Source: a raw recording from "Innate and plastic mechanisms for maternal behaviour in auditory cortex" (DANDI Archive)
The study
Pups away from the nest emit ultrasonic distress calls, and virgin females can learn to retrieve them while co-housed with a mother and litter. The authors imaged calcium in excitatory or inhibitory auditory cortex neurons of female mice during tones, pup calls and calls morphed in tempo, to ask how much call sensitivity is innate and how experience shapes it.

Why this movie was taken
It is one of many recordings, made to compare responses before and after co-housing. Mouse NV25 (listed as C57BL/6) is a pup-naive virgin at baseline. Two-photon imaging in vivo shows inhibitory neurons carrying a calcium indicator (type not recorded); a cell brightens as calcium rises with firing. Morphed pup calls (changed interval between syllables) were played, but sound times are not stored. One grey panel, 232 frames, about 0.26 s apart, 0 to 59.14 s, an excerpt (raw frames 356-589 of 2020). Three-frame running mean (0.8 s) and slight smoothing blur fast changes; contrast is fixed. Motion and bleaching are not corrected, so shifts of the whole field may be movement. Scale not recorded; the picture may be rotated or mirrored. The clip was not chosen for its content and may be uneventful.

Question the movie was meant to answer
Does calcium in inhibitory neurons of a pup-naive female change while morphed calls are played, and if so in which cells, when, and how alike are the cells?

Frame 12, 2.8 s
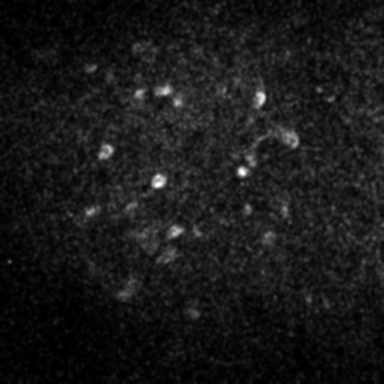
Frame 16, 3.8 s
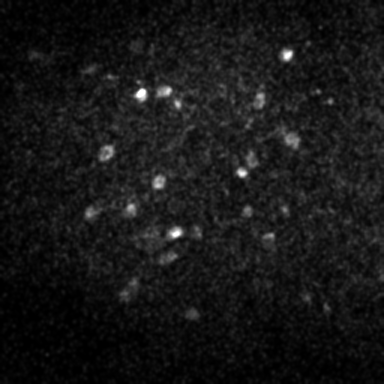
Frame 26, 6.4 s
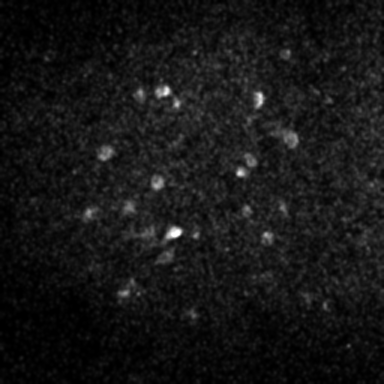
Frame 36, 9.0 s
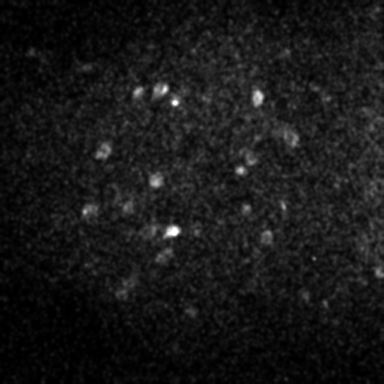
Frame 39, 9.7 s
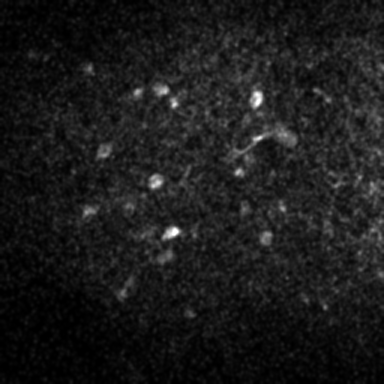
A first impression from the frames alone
Two separated small interneurons repeatedly brighten together. Frames: the small round soma rises near 3.3, 12.5, 21, 32 and 53.5 s, and the dim soma beside the bright lower cell rises with it. At 32.0 s the oval soma touching the small round one and the dendrite's parent soma barely change. The dendrite-rich level at 38.1, 43.8 and 49.2 s does not brighten the small round soma, so that depth alone does not produce the rises. The summary reports r = 0.6 for their faster changes, and a repeat in another recording of the same field. Established knowledge: cortical interneurons can be synchronised by common excitation or electrical coupling. Inference: the pair may belong to a co-active subtype-specific subgroup that exists before maternal experience.

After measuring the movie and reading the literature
Two small interneurons often brighten at similar times
In one mouse that had not met pups, two small inhibitory cells about 74 pixels apart reached peaks within half a second of each other in 7 of 11 cases over two one-minute clips, more often than chance, but why they do so was not tested and many other cells joined in during one clip.

The tests that would decide the cause cannot be run: no sound, running or pupil record, no depth stack, no cell marker. What follows concerns two cells, in two one-minute baseline clips from one mouse.

A small round soma beside the curving dendrite and a dim soma about 74 pixels away brighten at similar times. After registration and neuropil subtraction their faster fluctuations correlate at 0.63 with zero lag. Peak counting is less generous than the first reader: 3 of the 5 named events match, while near 12.5 and 21 s the detected peaks fall apart. The 3.3 s event is shared by many cells. The 32 s event is the cleanest: the touching oval soma and the dendrite's parent fall.

In the sister baseline clip the same two cells correlate at 0.83, and 4 of 6 peaks match. Pooled, 7 of 11 peaks of the round cell are matched within half a second, which no time shift reproduced. That repeat matters, because in the main clip alone a best-of-325 pair this strong arises in about 5% of shifted datasets.

Tissue movement was the first suspect. The dim cell runs partly opposite to the dendrite (-0.47), so focus does shape it. Removing dendrite and parent signals leaves 0.60 and 0.77; background components cut it further, to 0.41-0.54 and 0.20-0.36. Movement as main cause is unlikely but not excluded. Running averages and blur act locally and cannot link cells so far apart; every third frame gives the same result. Clipping affects only the round cell's main-clip peaks.

Is this a special pair? In the sister clip, no: a third soma follows both at 0.86 and 0.84, and 9 of 24 other cells correlate above 0.3 with both. In the main clip none does, and the third soma joins only 1 of 5 peaks. So a fixed trio is not supported, and which cells join varies. Shared input is the simplest reading, at about 60%, but inferred. Sound locking holds for the round cell's 40-frame timing (p 0.013), fails for the dim one, and fails for the background. Equally strong pairs occur in another field, another naive mouse and an experienced mouse, so maternal relevance has no support here.

Interneurons of one type are known to co-fluctuate: PV 0.56, VIP 0.28, one SST subgroup 0.31 in awake visual cortex (PMC6557841). All that is new is one unidentified auditory-cortex pair. The record and abstract do not mention it; the full paper could not be opened. Real, ordinary, unexplained.

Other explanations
1. Shared axial motion as main cause, about 15%. For: B is -0.47 with the dendrite, motion energy precedes rises by 1-2 s in the main clip (r 0.30-0.36), controls use only image-based depth proxies. Against: partial r 0.60 (main) and 0.77 (sister) after dendrite and parent, A low at the dendrite-rich level at 38-50 s, opposite motion-energy sign (about -0.3) in the sister clip.
2. Sound as the main common driver: contained in the shared-input reading, about 25%. For: A's 40-frame fold agrees between clips (r 0.73, p 0.013). Against: B's does not (r 0.03, p 0.49); combined background test p 0.30; the 40-frame trial length is my guess from recording lengths.
3. Chance selection of one pair, about 5%. For: family-wise p about 0.05 in the main clip. Against: the same pre-named pair repeats (0.83; no shift above 0.42).
4. Same subtype or electrical coupling as the main cause, about 15%. For: known for interneuron types; small round somata. Against: no marker or paired recording, and other cells join in the sister clip.
5. Optical crosstalk or neuropil, under 5%: sharp separate somata about 74 px apart.

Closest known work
Nearest: PMC6557841 (opened), awake mouse V1, two-photon. Within-type correlation: PV mean 0.56, VIP 0.28; SST has an uncorrelated and a correlated (0.31) subgroup. Same: interneurons co-fluctuate in subgroups. Differs: visual cortex, spontaneous activity, identified types, hundreds of cells. What is left as new: only that one unidentified pair in auditory cortex does it in a pup-naive female.
PMC9279161 (passages opened): V1; correlations between transcriptomic types follow an axis tied to brain state. Differs: visual cortex, known identity.
PMC10216262 (passages opened): auditory cortex SOM and non-SOM cells relate heterogeneously to running and pupil. Differs: no such interneuron pair in the passages read.
PMC5030095 (abstract only): locomotion raises VIP, SST and PV activity during visual stimulation.
PMC8387235 (passages opened): maternal auditory cortex by photometry and spikes; no interneuron-pair imaging in the passages read.

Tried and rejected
Axial motion as full explanation: not supported by proxy regressions, but true depth cannot be measured. Fixed A-B-R1 trio: all three peak together at 1 of 5 A peaks in the main clip against 4 of 6 in the sister clip; B-R1 0.14, shift p 0.22 in the main clip; rejected as stable. Trial folding: A 0.24 and neuropil 0.26 at 38 frames, B 0.05; combined p 0.30; inconclusive. Motion energy: opposite signs in the two clips. Uniqueness: rejected; auto-placed regions give r >= 0.6 in 0.7% and 2.1% of pairs in this field, 1.1% NV25 second field, 1.8% NV47, 3.9% EV44 (may include split cells). An earlier statement that T1-TRR is mainly one event is withdrawn: 0.54 without it.
Clipping: A has 2.9% clipped pixels, in 46 main-clip frames, so its peaks are understated; B and R1 have none, and the sister clip none.
Processing: the 3-frame mean widens peaks and hides order below about 0.8 s, but acts on each pixel alone and cannot couple distant cells; every third frame still gives 0.57-0.65 and 0.76-0.81. The 0.9 px blur is far smaller than 74 px. Excerpting: each clip is 234 raw frames of 2020, so stability beyond two minutes is unknown.

